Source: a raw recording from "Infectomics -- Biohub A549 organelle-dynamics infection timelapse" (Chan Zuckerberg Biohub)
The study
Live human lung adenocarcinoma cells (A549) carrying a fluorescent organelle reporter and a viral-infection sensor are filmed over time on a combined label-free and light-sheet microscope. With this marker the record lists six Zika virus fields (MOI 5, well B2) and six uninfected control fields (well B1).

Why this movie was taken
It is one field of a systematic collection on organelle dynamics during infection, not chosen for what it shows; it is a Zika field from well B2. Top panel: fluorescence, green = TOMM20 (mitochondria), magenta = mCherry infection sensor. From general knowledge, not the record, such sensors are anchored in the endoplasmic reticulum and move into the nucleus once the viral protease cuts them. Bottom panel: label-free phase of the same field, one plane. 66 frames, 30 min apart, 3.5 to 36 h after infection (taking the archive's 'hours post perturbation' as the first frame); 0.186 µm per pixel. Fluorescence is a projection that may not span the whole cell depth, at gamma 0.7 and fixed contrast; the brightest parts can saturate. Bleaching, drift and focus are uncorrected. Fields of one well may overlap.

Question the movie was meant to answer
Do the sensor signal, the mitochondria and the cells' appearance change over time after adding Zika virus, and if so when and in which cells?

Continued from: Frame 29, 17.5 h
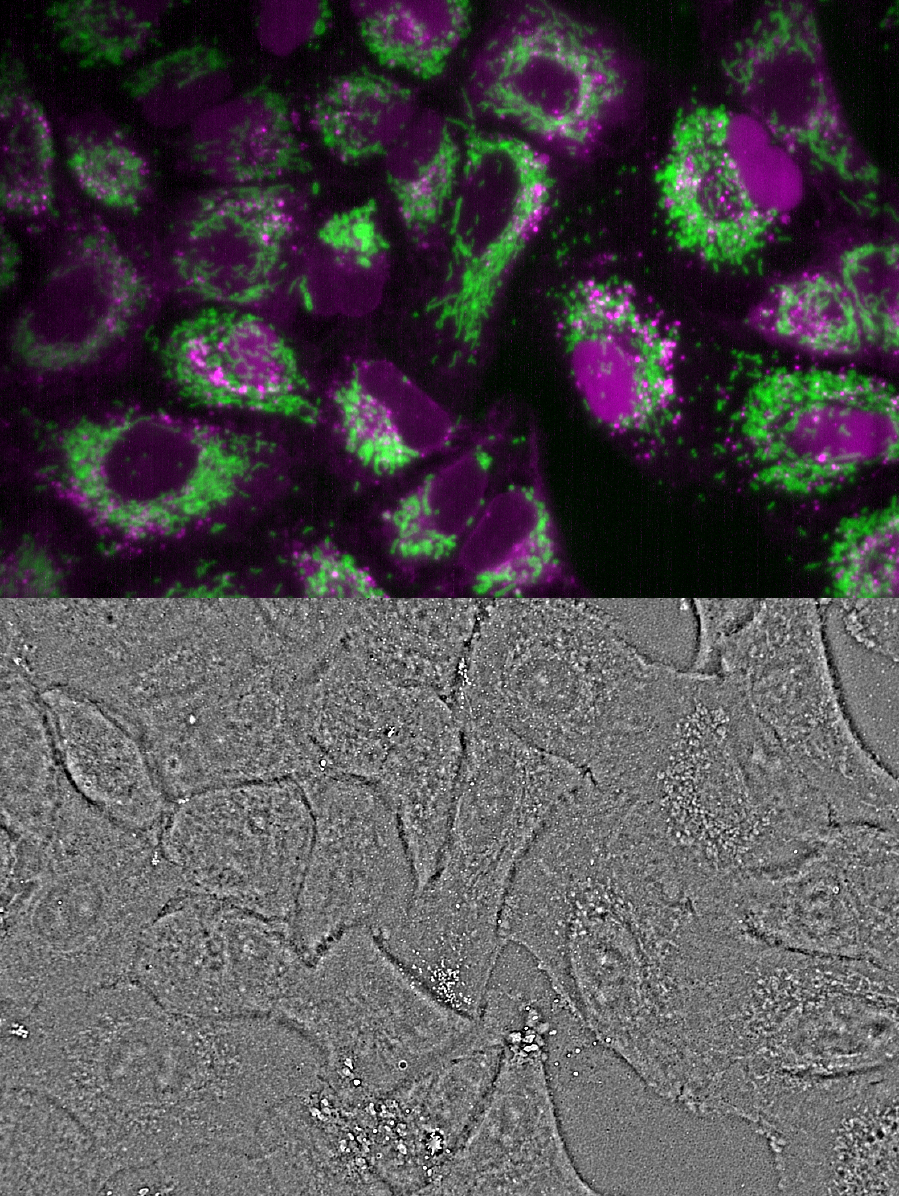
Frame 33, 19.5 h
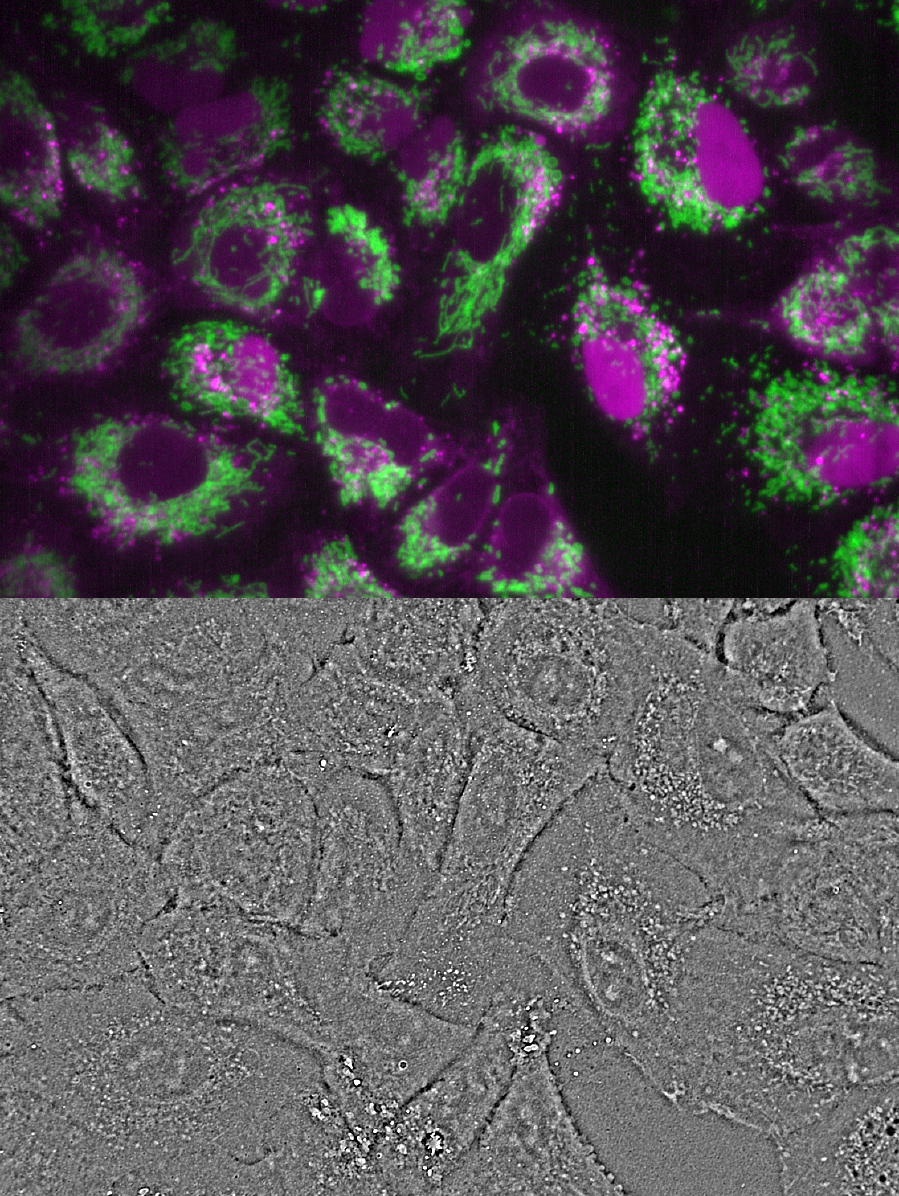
A cell at the upper right divides, while the earlier candidates keep gaining nuclear mCherry, so protease activity still looks confined to some cells. The dividing cell is flat at 18.5 h, contracted and thick-edged by 19.0 h, and two separate daughters with their own mitochondrial clusters by 19.5 h. Neither nucleus is bright, although both cells are compact, so thickness after division does not always mimic a sensor gain.

The puncta-rich cell left of centre now matches the upper and lower right-hand candidates in nuclear mCherry, an increase sustained since about 11 h, so cleavage explains it better than uncovering by shifting puncta. The two daughters of the 8 h division beside the tapered cell begin to brighten together, to nearly twice their 15 h level, as expected if both inherited infection or were infected at about the same time. The upper-edge nucleus flagged earlier leaves view, but its right neighbour's nucleus now stands out.

The upper candidate's notched nucleus becomes a smooth oval, so that notch was reversible deformation rather than lasting infection damage. The candidates also have coarse perinuclear granules, perhaps lipid droplets or endolysosomes, already present at 17.5 h. The lower-left nucleus stays dark.

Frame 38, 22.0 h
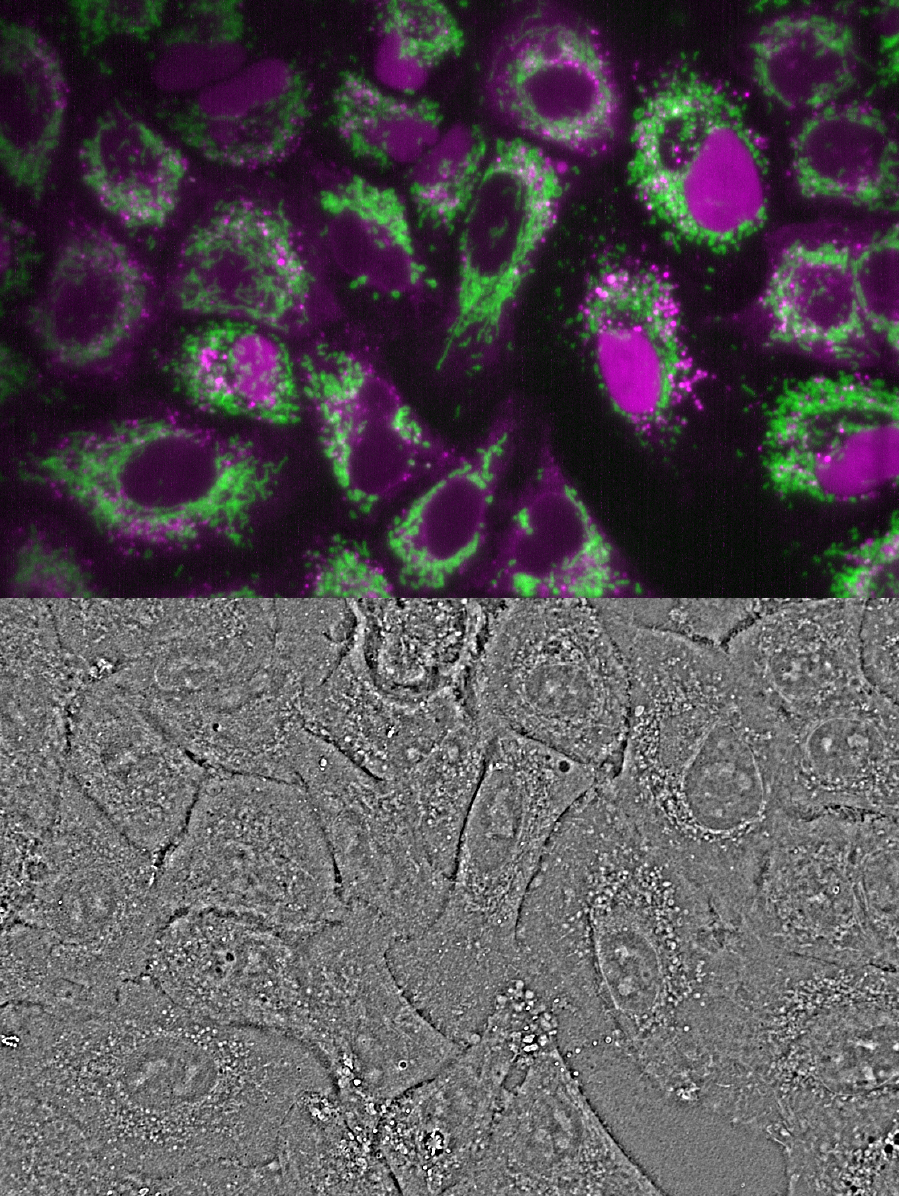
The three right-hand candidates and the puncta-rich cell keep strong nuclear mCherry, the latter as bright as the upper and lower candidates, as sustained protease activity would produce. Their mitochondria continue to rearrange without collapsing. In the upper one, mitochondria and granules come to surround more of the nucleus, and a rounded pocket nearly free of mitochondria sharpens beside it. Zika concentrates ER into perinuclear replication compartments in other cells (PMC10754076), and in A549 cells these gather on one side of the nucleus by 24 h (PMC13288479), so this pocket could be one. A Golgi-centrosome region or vacuole is equally possible without an ER marker.

The two sisters left of the tapered cell rise to about three times their starting nuclear level while remaining flat, which makes them convincing sensor-positive cells. The upper-right daughters re-spread, with mitochondria encircling flat, dim nuclei, so recent division has left no lasting sensor gain there.

At the upper edge, the cell whose nucleus stood out at 19.5 h rounds up by 21.0 h and remains so. Its mCherry-filled nucleus shrinks from about 200 µm² to under half that between 20.5 and 21.0 h while growing brighter, so this is nuclear condensation rather than open mitosis, and probably early death. The lower-left nucleus stays dark.

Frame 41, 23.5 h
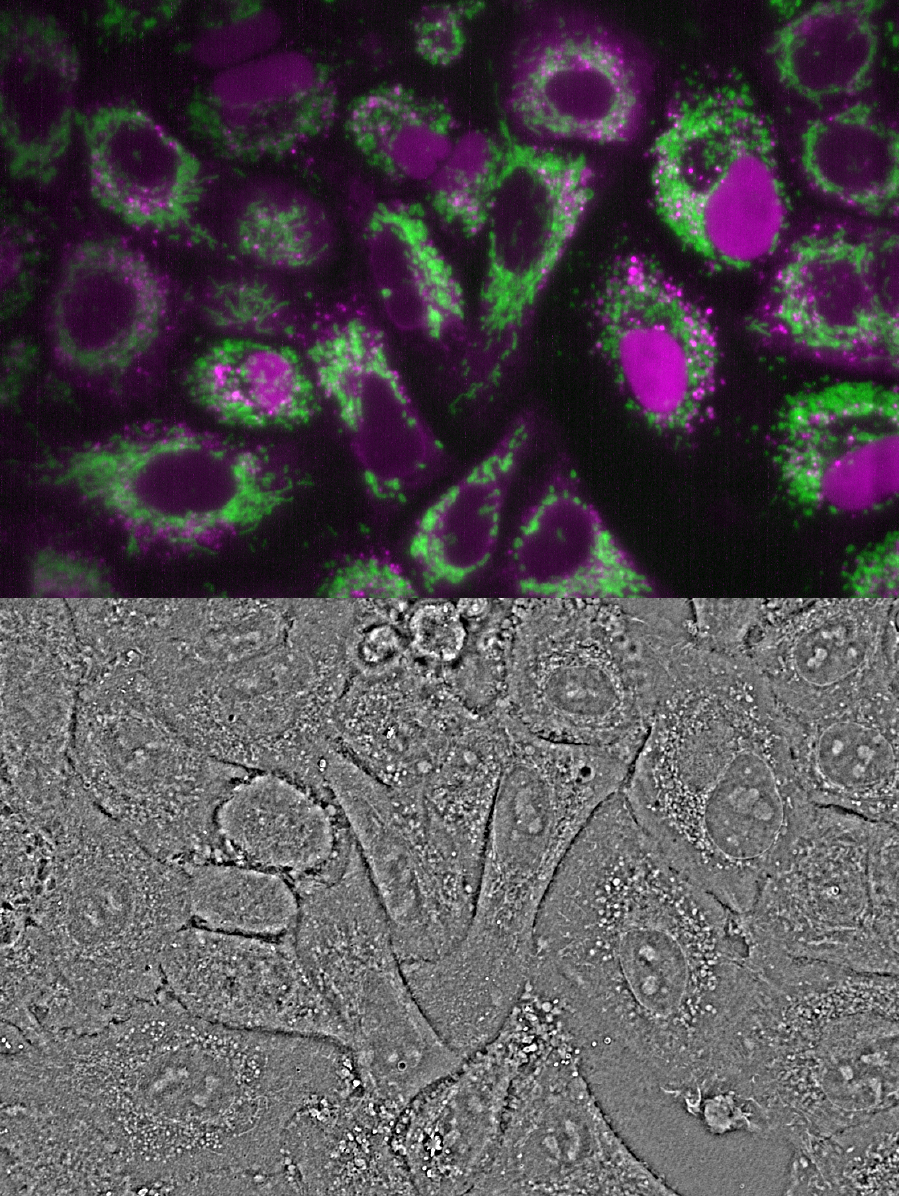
A cell directly above the puncta-rich candidate divides, so mitosis continues in the field at 23.5 h. It is still flat at 22.5 h, rounds up with retraction fibres by 23.0 h, and by 23.5 h forms two daughters with separate mitochondrial clusters and no bright nuclear mCherry.

The upper-edge cell, by contrast, now probably dies. After its nucleus condensed around 21.0 h, it breaks into several rounded bodies by 23.5 h, with a small mitochondrial remnant but no compact mCherry. Membrane rupture could release the mCherry that abruptly, though movement out of the light sheet could also hide it. Its clear nuclear signal beforehand makes virus-induced death plausible, not proven.

The three right-hand candidates and the puncta-rich one remain attached with strong nuclear mCherry, and the sister pair left of the tapered cell keeps its gain. The upper candidate's pocket persists but contains sensor puncta, so it isn't an empty vacuole; a Golgi-endolysosomal region or replication zone remains possible. The tapered cell's distal mitochondria spread into separate short threads, probably by transport and fission.

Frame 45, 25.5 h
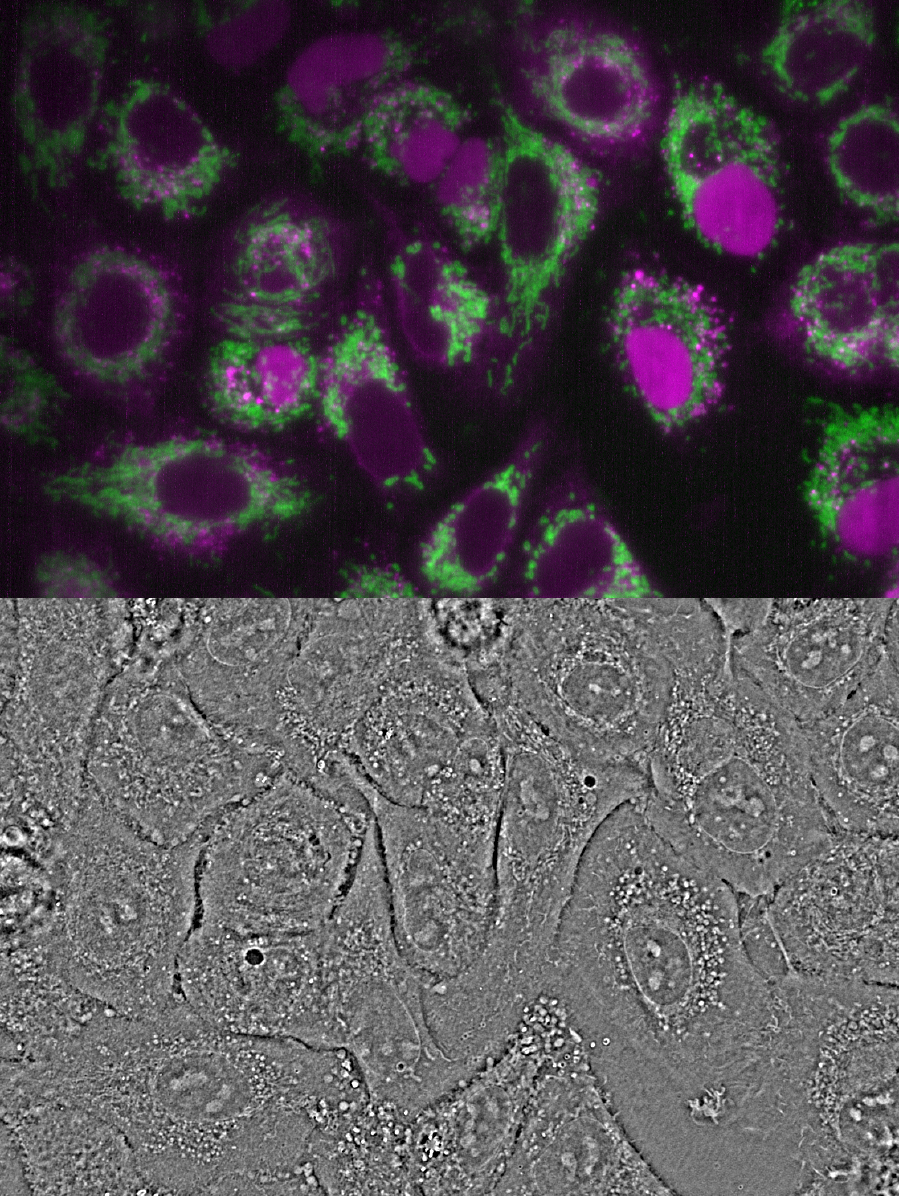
Infection and cell-cycle behaviour continue to diverge between neighbouring cells. The daughters above the puncta-rich candidate flatten within half an hour, by 24.0 h; by 25.5 h the upper has spread its mitochondria in curved arrays around a dim nucleus, while the lower lies as a narrow band, neither showing sensor gain. Their puncta-rich neighbour keeps its strong nuclear mCherry, now less obscured as puncta gather to one side. A dark droplet or vacuole shows in it again by 25.0 h; a similar one came and went from about 10 to 18.5 h, so it cannot mark a late infection stage.

The three right-hand candidates remain attached and bright. The upper one's nucleus rounds up while its pocket persists, and the left one keeps short mitochondria among perinuclear granules, so cleavage still hasn't led to visible collapse. The paired nuclei left of the tapered cell, the sisters of the 8 h division, now hold about three times their 15 h signal while flat. The mobile cell at the upper edge is the dim-TOMM20 candidate, whose nucleus has stayed bright since about 14 h. Both are therefore genuine, if less intense, sensor-positive cells.

The broken upper-edge cell condenses into a granular clump and its mitochondrial remnant disappears, supporting death.

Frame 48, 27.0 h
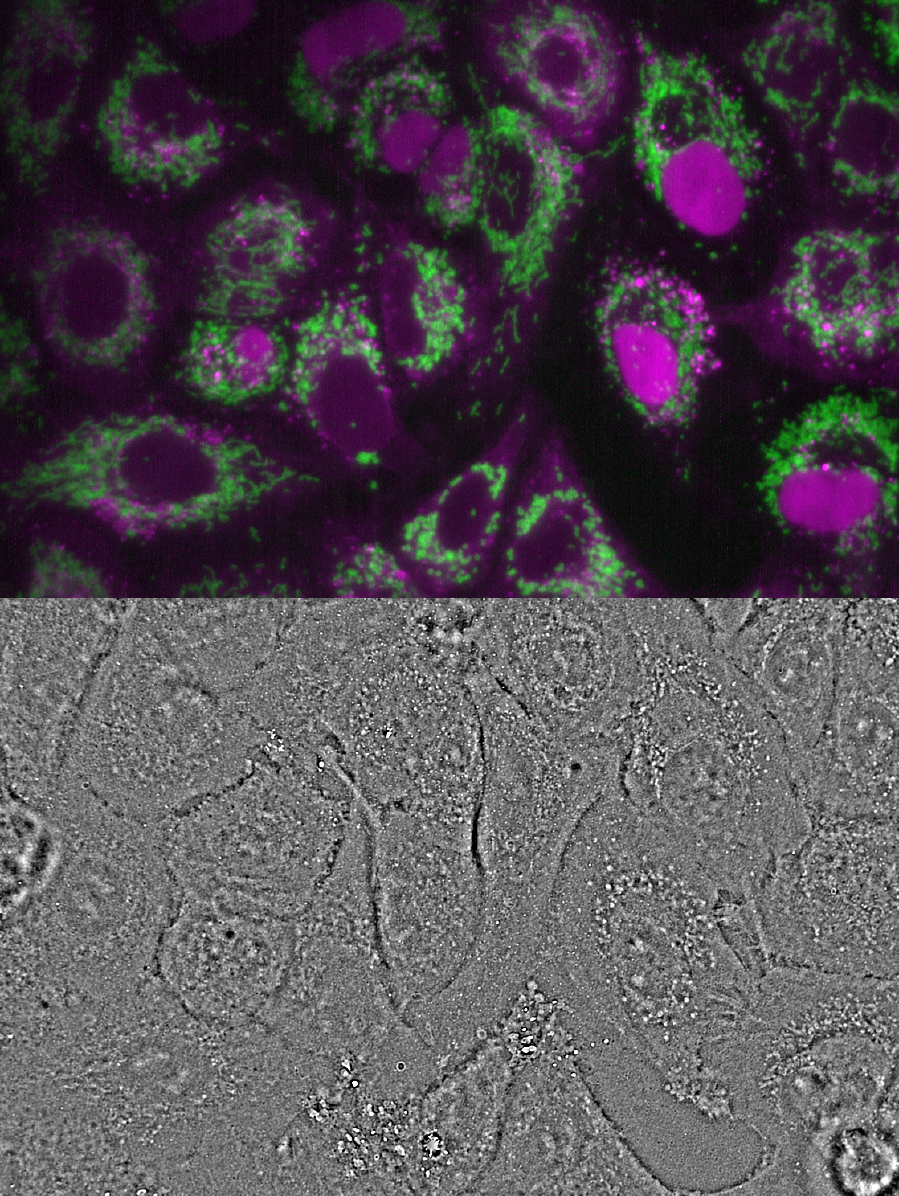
The strongest sensor-positive cells now share a pattern beyond nuclear mCherry: a mitochondria-poor area beside the nucleus. As the lower right-hand candidate comes fully into view, it shows one, with mitochondria arching around it and the adjoining nuclear edge slightly indented by 26.5 to 27.0 h. The upper candidate keeps its similar pocket. An expanded ER replication zone gains some support, but both areas hold sensor puncta, so a Golgi-endolysosomal region remains possible.

The left candidate stays bright and attached while its nucleus becomes smaller and more angular, and puncta gather along its outer side. It extends a tapered process into free space, so it is still remodelling its cytoskeleton. The puncta-rich candidate retains nuclear mCherry in a smaller visible area, within a rounder outline, perhaps early contraction.

In several dim-nucleus cells, mitochondrial threads now cross the nucleus together; a focus shift probably contributes, so this isn't an infection response. No cell clearly divides.

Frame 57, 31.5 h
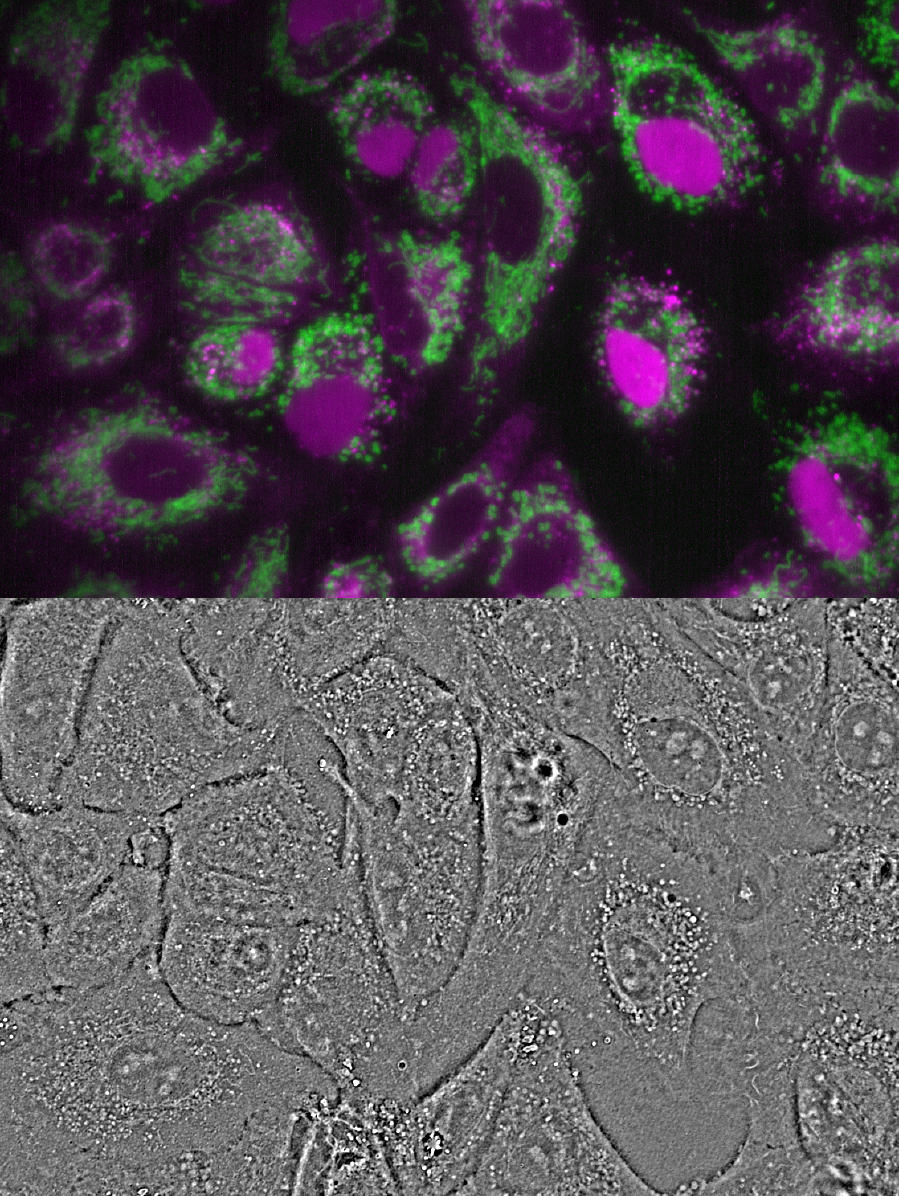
Another cell probably begins to show viral protease activity: just right of the puncta-rich candidate, nuclear mCherry rises gradually from dim at 27.0 h to about twice that by 31.5 h. Its mitochondria gather on one side, but its nucleus was already exposed, so sensor release fits better than uncovering. The sister pair left of the tapered cell also brightens further, the left one by nearly half. The puncta-rich candidate stays attached and strongly positive, which weakens my suggestion of contraction.

The three right-hand candidates remain bright. The left one's nucleus shrinks to about 120 µm², from about 150 µm² at 24 to 25.5 h, and becomes more intense as its process retracts by 31.5 h. Its total nuclear signal barely changes, so concentration may explain much of that late brightening. Its sparse, short mitochondria lie among puncta and granules, perhaps early stress. The lower candidate's nucleus elongates and turns, while its pocket and the upper one's persist.

A dim-nucleus cell at the left edge still divides, rounding by 30.0 h, splitting by 30.5 h and re-spreading as two daughters by 31.5 h. The dead cell's clump probably drifts onto the tapered cell, whose mitochondria stay threadlike.

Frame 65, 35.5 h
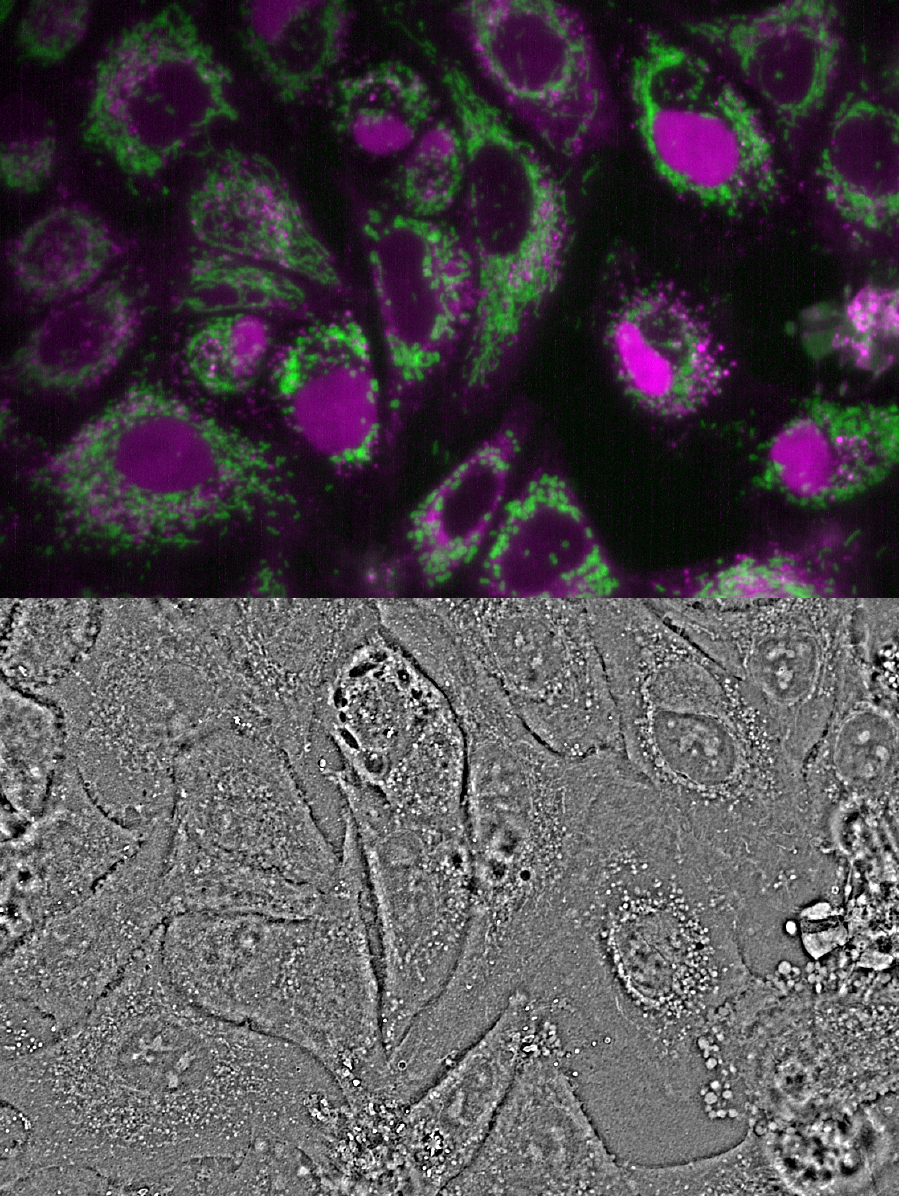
Cell damage is now spreading, though not only among sensor-bright cells. The right-edge cell, whose nucleus never clearly brightened, rounds up on retraction fibres by 33.0 h and becomes a mass of blebs by 33.5 to 34.0 h. Pale blebs with diffuse signal follow, fitting apoptotic-like death. Its link to Zika is unproven, because death without obvious sensor cleavage also occurs. At the upper left edge, a cell without a bright nucleus probably divides instead: it narrows and rounds by 33.5 h and holds two separate mitochondrial clusters by 34.5 h.

The lower right-hand candidate withdraws the margin facing its dying neighbour, on retraction fibres, by 33.5 to 34.0 h, then contracts. Between 35.0 and 35.5 h its nucleus shrinks from about 170 to 105 µm² and rounds up, its mitochondria-poor area is compressed, and vesicles lie along its abandoned margin. Its mCherry stays nuclear, arguing against open mitosis and for early damage.

The left candidate's nucleus narrows to about 80 µm² as a mitochondria-poor pocket becomes clear beside it. The upper candidate remains spread. The left member of the sister pair develops vacuoles from 34.5 h; Zika causes ER-derived vacuolation in other cells (PMC6971992), but their origin here is unknown. The cell that turned positive by 31.5 h clumps its mitochondria around its nucleus. The long-dark lower-left nucleus gains about half since 31.5 h while the tapered cell's does not, so late cleavage is likely.

